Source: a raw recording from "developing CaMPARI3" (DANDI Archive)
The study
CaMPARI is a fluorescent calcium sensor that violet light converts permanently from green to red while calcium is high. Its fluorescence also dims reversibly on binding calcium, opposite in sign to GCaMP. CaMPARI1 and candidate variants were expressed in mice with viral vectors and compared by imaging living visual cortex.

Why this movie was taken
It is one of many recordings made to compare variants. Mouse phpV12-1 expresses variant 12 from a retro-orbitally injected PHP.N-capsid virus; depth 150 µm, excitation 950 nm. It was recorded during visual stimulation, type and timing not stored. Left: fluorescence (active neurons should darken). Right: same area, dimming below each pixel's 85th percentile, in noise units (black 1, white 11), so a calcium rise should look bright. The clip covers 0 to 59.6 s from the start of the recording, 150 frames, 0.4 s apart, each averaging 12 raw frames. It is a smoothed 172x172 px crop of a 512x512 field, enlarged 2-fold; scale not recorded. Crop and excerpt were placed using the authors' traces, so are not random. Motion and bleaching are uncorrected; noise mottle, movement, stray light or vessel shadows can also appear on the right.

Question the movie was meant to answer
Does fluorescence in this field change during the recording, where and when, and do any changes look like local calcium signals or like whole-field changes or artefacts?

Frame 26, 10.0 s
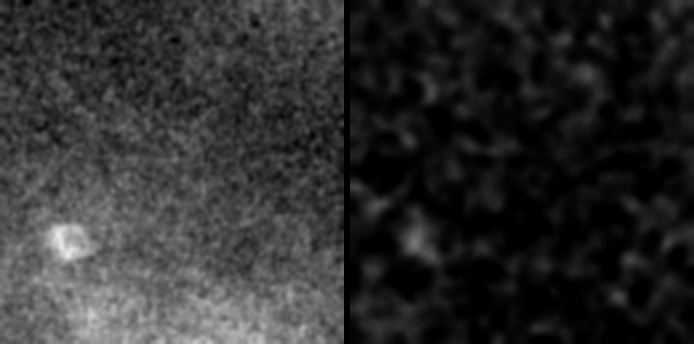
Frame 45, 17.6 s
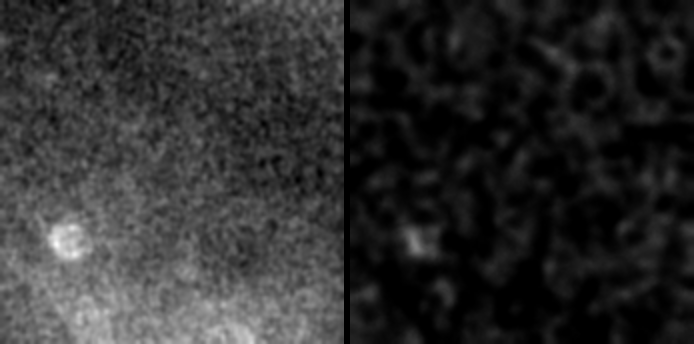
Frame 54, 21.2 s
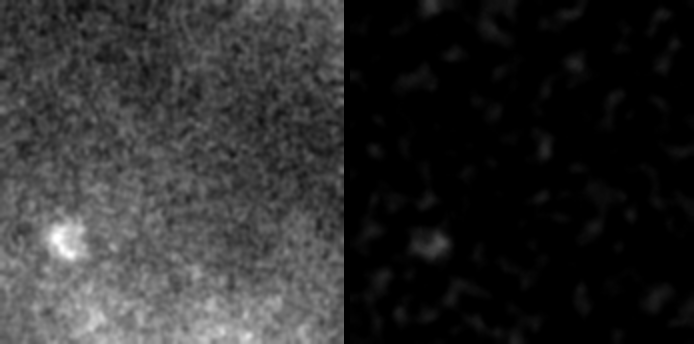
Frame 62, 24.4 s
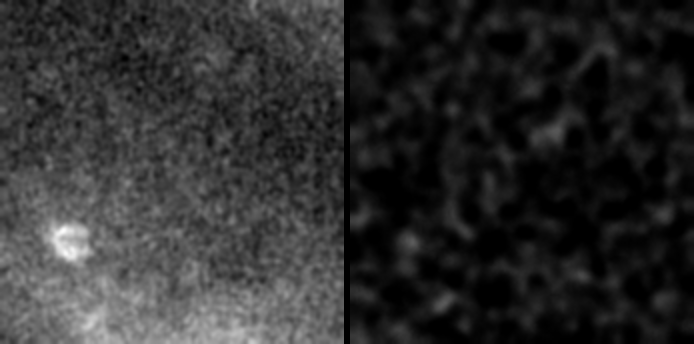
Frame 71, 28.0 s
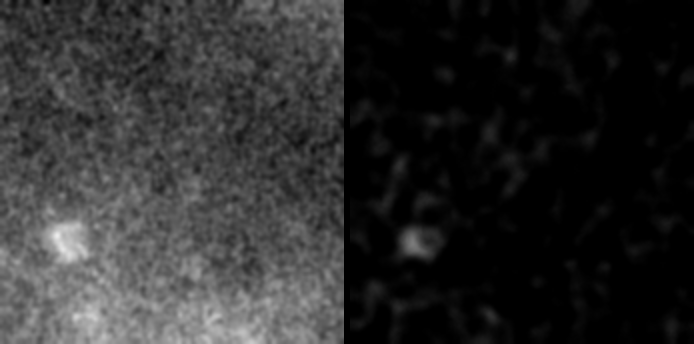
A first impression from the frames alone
Almost every dimming of the neuron starts in the low-light half of the 8 s cycle, so the lifts may be the gray screen and the gaps the gratings. Seen: the dimmings begin near 9.2, 16.4, 24.8, 32.8, about 47-49 and 51.2 s. All fall between shared lifts, or at a lift's end; only the shallow 28.8-30.4 s rebound falls inside a lift. In the two deepest events the fall lasts about 2 s and recovery begins about when the next lift starts (about 12 and 27.2 s). Inference: the notes assumed that lifts mark gratings, which required an offset response and made the 52 s event an exception. If the dimmer phase is the grating, these become ordinary responses during the stimulus, and the 52 s event is a late response in its window. Variable depth could then be tuning. This is one cell and few cycles, with the polarity of the light unknown, so chance remains possible.

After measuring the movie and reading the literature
Neuron's dimmings probably follow gratings, not accompany them
One neuron in mouse visual cortex starts most of its sharp calcium dimmings in the dimmer half of an 8-second light cycle, but the surrounding tissue in this movie and clearly in three of five others dims when the other half begins, so the brighter half is more likely the visual stimulus and this neuron either fires after it or only seems timed to it.

Which half of the light cycle is the grating cannot be tested directly: no stimulus log exists. What follows is indirect.

One bright neuron in mouse visual cortex dims repeatedly, as a CaMPARI cell should when calcium rises. The dimming is local: its variation is about four times that of any control patch, with drift of a pixel or less. The first reader saw that most dimmings begin when a weak field-wide light is low, and proposed that the low half is the grating.

The timing is partly right. The light is additive, equal in dark and bright tissue, and alternates with a period near 8 s, bright from about 4 s. Of frames with steep falls, 88% of 24 lie in the low half, but shift tests give only p 0.04-0.09. Two of seven cycles have slow falls in the bright half, two have no dimming in the low half, and the folded soma level shows no difference between halves (p 0.90).

The proposed polarity fits poorly with the other recordings. Counted from recording start, light is high in seconds 4-8 of each 8 s here and, clearly, in another mouse. To see tissue without the added light, I measured how strongly each frame reproduces the mean image. In the five other movies pooled, this gain is lower in the same half (p 0.0002) and falls at second 4 in 25 of 34 cycles; in the main movie it falls in 5 of 6. The pooled result survives leaving out any movie, and the half difference keeps its sign without the selected dip; lateral movement does not explain it. Cells there dim in the same half (p 0.02). Three movies carry it convincingly, one weakly, and rec_15978779 not at all (2 of 7). No movie alone is strong in the shift test (p 0.04-0.40), and the main movie alone is p 0.087.

Seen, then, is a shared dimming of neuropil at the start of the bright half. That it is calcium, evoked by gratings, is inferred. The nearest paper opened, PMC9871923, used gratings for 4 s followed by 4 s of gray, eight directions and five repeats: 320 s, against 321 s here. I put the bright half as grating at about 78%. A gray-onset response, axial movement or blood-volume change remain untested.

If so, this neuron's sharp calcium rises begin around or after grating offset, opposite to the neuropil. It might be an offset cell, a known class, but with one cell and seven cycles coincidence or delayed activity is more likely. No paper for this dataset was found.

Excerpting chose a clear dip and may flatter the cell; it does not set the neuropil phase. Folding the full 321 s trace with the direction order would settle the matter.

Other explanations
1) First reader's reading (dim half = grating): about 18%. For: the main cell's sharp falls (p 0.04-0.09) would be ordinary responses, and a program could begin with gray. Against: neuropil in the other movies dims from the opposite transition (25/34 cycles), and in this movie too (5/6).
2) Detector gain sag caused by the light: about 4%. For: gain falls as light rises. Against: in the fold the gain dips and then recovers while light stays high, and rec_15980094 loses 5-17% with no clear light rise.
3) Stimulus-locked movement instead of calcium in the neuropil: lateral movement tested and not supported (correlation of gain with displacement -0.18 to 0.05; no half difference in displacement). Axial movement or blood-volume change is untested; either would still be locked to an event at 4 mod 8.
4) Main recording's stimulus delayed by 4 s relative to the others: not supported, because light and neuropil gain have the same phase re recording start as the others, though the main-movie tests are weak. Included in rival 1.
5) Coincidence for the main cell, about 70% together with spontaneous or delayed activity: one cell, exceptions in 4 of 14 half-cycles, no fold effect.

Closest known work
Nearest: PMC9871923 (opened): CaMPARI1 vs CaMPARI2 in mouse V1, 950 nm, 512x512 at 30 frames/s, gratings 4 s followed by 4 or 8 s gray, 8 directions, 5 repeats, LCD behind blue Plexiglass to limit light entering the detectors; tuned cells dim during gratings. By its caption, Fig. 4A shows example traces of tuned and oriented cells (not viewable). Same: sensor family, protocol, stimulus-driven dimming, awareness of light leak. Differs: no offset cell or light-leak timing in the passages read; viral delivery; not stated to be this dataset. Left as new: only an unproven offset-like cell, and the use of leaked light plus neuropil gain to recover stimulus phase.
PMC10570384 (opened): same monitor; 4 s grating then 4 s gray for jGCaMP7s.
PMC6202339 (opened): CaMPARI2; 4 s grating then 8 s blank.
PMC4537103 (opened): late V1 reactivation after brief grating flashes, mentions the well-known OFF response; late field response not evident for flashes over 200 ms.
PMC7574469 (opened): nothing relevant. PMC6971207 and PMC9072422 (ON/OFF domains in mouse V1): seen in search only.

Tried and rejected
Fold of main soma level at 8 s: no half difference (p 0.90). Main neuropil gain change at transitions: p 0.87; main half difference p 0.087, fine structure p 0.033, smooth part p 0.17. Search for 1 Hz grating ripple: no clear peak, but 0.4 s smoothing would nearly abolish it, so uninformative. Additive light in the other movies: inconsistent except rec_15978818. rec_15978779: no 8 s phase (half difference -0.13, 2/7 cycles); its dark region has a 2.9 s oscillation. Phase-randomised tests of single movies: gain p 0.003 (rec_15978818), 0.095, 0.215, 0.40, 0.59; no single cell in the other movies significant. Excerpting and projection: crop and excerpt were chosen for a clear dip, which could favour the cell's dimming but not the gain phase, which survives removing that dip. Averaging of 12 raw frames and 0.4 s smoothing blur onsets by roughly half a second and cannot create an 8 s phase; single-plane recording leaves axial movement unresolved. First registration attempt failed on a library argument and was repeated.

